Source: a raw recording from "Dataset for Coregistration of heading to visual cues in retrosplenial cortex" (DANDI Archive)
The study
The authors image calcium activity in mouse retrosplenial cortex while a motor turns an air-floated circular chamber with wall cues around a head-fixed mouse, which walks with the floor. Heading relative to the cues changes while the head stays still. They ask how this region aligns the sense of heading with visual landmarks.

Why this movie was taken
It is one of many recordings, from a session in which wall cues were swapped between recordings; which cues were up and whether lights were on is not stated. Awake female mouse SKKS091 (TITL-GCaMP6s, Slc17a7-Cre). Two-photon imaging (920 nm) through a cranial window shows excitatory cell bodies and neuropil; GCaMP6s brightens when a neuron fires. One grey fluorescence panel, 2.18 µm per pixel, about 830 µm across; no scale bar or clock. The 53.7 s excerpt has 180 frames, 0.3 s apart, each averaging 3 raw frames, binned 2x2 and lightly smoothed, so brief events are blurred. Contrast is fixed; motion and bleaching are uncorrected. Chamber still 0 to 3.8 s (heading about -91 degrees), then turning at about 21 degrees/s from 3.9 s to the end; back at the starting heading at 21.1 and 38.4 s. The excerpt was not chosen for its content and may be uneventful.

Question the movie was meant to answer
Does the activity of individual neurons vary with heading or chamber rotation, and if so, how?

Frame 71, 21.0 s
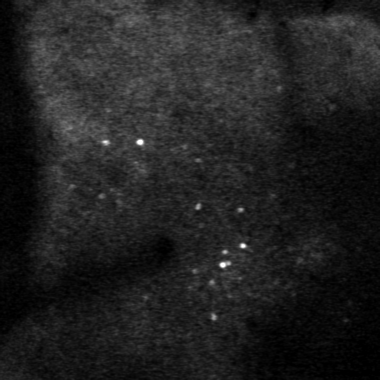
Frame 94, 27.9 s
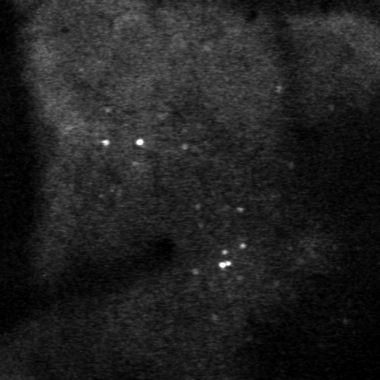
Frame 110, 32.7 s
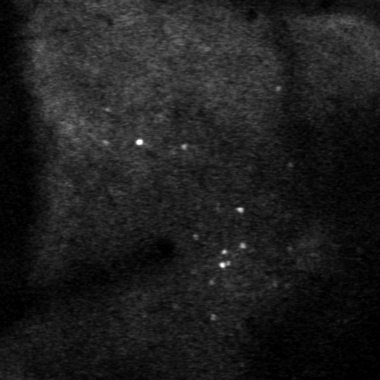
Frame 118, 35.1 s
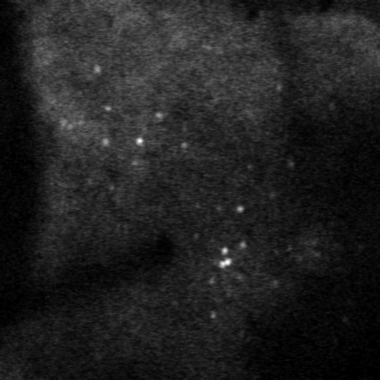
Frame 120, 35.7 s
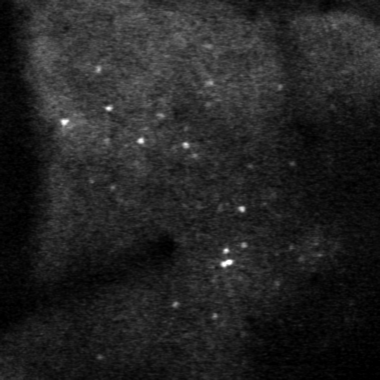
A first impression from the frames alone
Field-wide activity rises fall in the same heading sector on all three turns. Shared neuropil rises during rotation begin at 16.8 s, 33.3 s and 49.8 s. Using the stated turn times, these are about 270, 254 and 237 degrees past the starting heading, so all three start within roughly 35 degrees of each other, about one turn apart. The events differ greatly in size (modest, about 40%, about 10%), and tissue shifts accompany all of them. Either the whole network responds to a view or heading, or something in the rig at that chamber angle (seam, tether, airflow, a particular cue) repeatedly makes the mouse move or become aroused. The second possibility would make many non-heading cells look heading-tuned. The rise at 0.9 s, with the chamber still at another heading, shows that the sector is not required.

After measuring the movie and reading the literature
Three look-alike brain brightenings are probably a coincidence
The mouse's brain field does brighten three times at roughly the same chamber angle, but it brightens 10 to 13 times in under three turns at angles all round the circle, and shuffling the event times usually gives such a match by chance, so this clip gives no good evidence of a response to heading.

First, what cannot be tested: with under three turns and no behaviour video, neither the cause of any rise nor a weak angle effect can be settled.

The question is whether the retrosplenial field lights up as a whole at one chamber angle. If so, either the network answers a view, or the rig disturbs the mouse and many cells could look heading-tuned for the wrong reason.

The three rises are real. The field climbs from 16.8, about 33 and about 49.8 s, by 12%, about 40% and 12%, over nearly the whole field, with or without registration and away from bright cells. The stated angles are correct. Each frame averages three raw frames, which blurs but cannot create rises lasting seconds. The excerpting matters more: it leaves too few turns to establish a pattern.

What fails is that these three belong together. They are 3 of 10-13 onsets, spread round the circle, several outside the sector as large as the two smaller ones. Shuffled intervals give a triple this tight in 58-94% of shuffles at settings keeping nine or more onsets. Onset angles are not clustered (p 0.33) and heading explains no more of the signal than a phase-randomised version (p 0.35). An added 15% bump is detected; 5% is missed.

Some measurements lean the other way. Testing only the reader's sector, rises there are larger than elsewhere (p 0.02), but the sector was chosen from this clip. The fair test is the other clips. Both of the same mouse have onsets there on 3 of 3 passes, yet chance predicts this often (p 0.13-0.62), and 0 of 5 clips reach significance. Displacement varied with heading in two clips of another subject id (uncorrected p 0.04 and 0.01).

Tissue shifts do not bind the events. Displacement around rises is no greater than at other times. The large event brightens for nearly two seconds before its burst at 35.1 s, and bursts above 1.5 pixels fall only on turn 2. During the burst different cells come into view, which I infer is axial movement.

The best reading is coincidence among irregular events. The large event would fit a bout of movement or arousal (inference); locomotion modulation of retrosplenial neurons and wide co-activation with walking are published. I found no field signal against angle in the source passages read; its per-trial shift null and neuropil correction should average out irregular shared events (inference). Nothing new is established.

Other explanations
(1) Whole network responds to a heading or view, about 5%. For: sector rise p 0.02 (post hoc). Against: level below average there on turn 2 (0.90), no clustering, 0 of 5 other clips significant.
(2) A rig feature at that angle disturbs the mouse, about 6%. For: both same-mouse clips also have onsets there on 3 of 3 passes; a shift burst follows event 2. Against: chance predicts those counts (p 0.13-0.62); bursts over 1.5 px only on turn 2 at scattered angles; displacement against heading p 0.25 in this clip. In clips other2 and other5 displacement against heading gave uncorrected p 0.04 and 0.01, so rig-locked shifts in general are not excluded.
(3) Axial motion rather than activity, as the source of a rise. Partly likely for 35-36.5 s: a different set of cells appears at frames 119-122 and correlation to the reference falls to 0.90. It explains less well the slow start at 33.3-35 s and the brightness at 37-39 s, when the usual cells are back. For small events the field's correlation with y-shift is 0.20-0.36 in this clip (up to 0.52 in other5), so a contribution is not excluded.
(4) Processing: registration is excluded, since the unregistered trace correlates at 0.987. Saturation is 0.02% of pixels. Haemodynamic occlusion untested.

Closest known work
Nearest for the data: PMC10082791 (opened): same recordings; single-cell heading tuning; no field signal against angle found in passages read. 
Nearest for the kind of event: PMC7438634 (opened, passages): locomotion modulates retrosplenial neurons more than V1, in dark and light; same area and method, but running measured and no rotating chamber or sector. 
PMC11136495 (opened, passages): large groups of neurons across dorsal cortex co-activate with walking and whisking; behaviour measured, no heading. 
PMC7318612 (abstract only): z-motion artefacts with motor behaviour. 
PMC12119086 (opening only): haemodynamic occlusion in two-photon imaging. 
Left as new: nothing established.

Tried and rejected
Detector settings varied (smoothing 0.6 or 1 frame; prominence 0.01-0.04; amplitude 2, 5, 8%): same conclusion. A turn 1 to turn 3 correlation of 0.69 looked like repetition; I attribute it mainly to both turns starting in the decay of an earlier rise, and it falls to 0.28 over 60-300 degrees. Same-heading passes at 3.0, 21.1 and 38.4 s gave 1.09, 0.985 and 1.13. Bright-spot check: 131 spots, median correlation one turn apart -0.13 raw, -0.12 after neuropil correction; field-coupled spots hardly repeat more (r 0.10). Sector-specific test in all six clips and injected-bump control run. Not runnable: the full recordings, reversed rotation, known darkness, behaviour video.

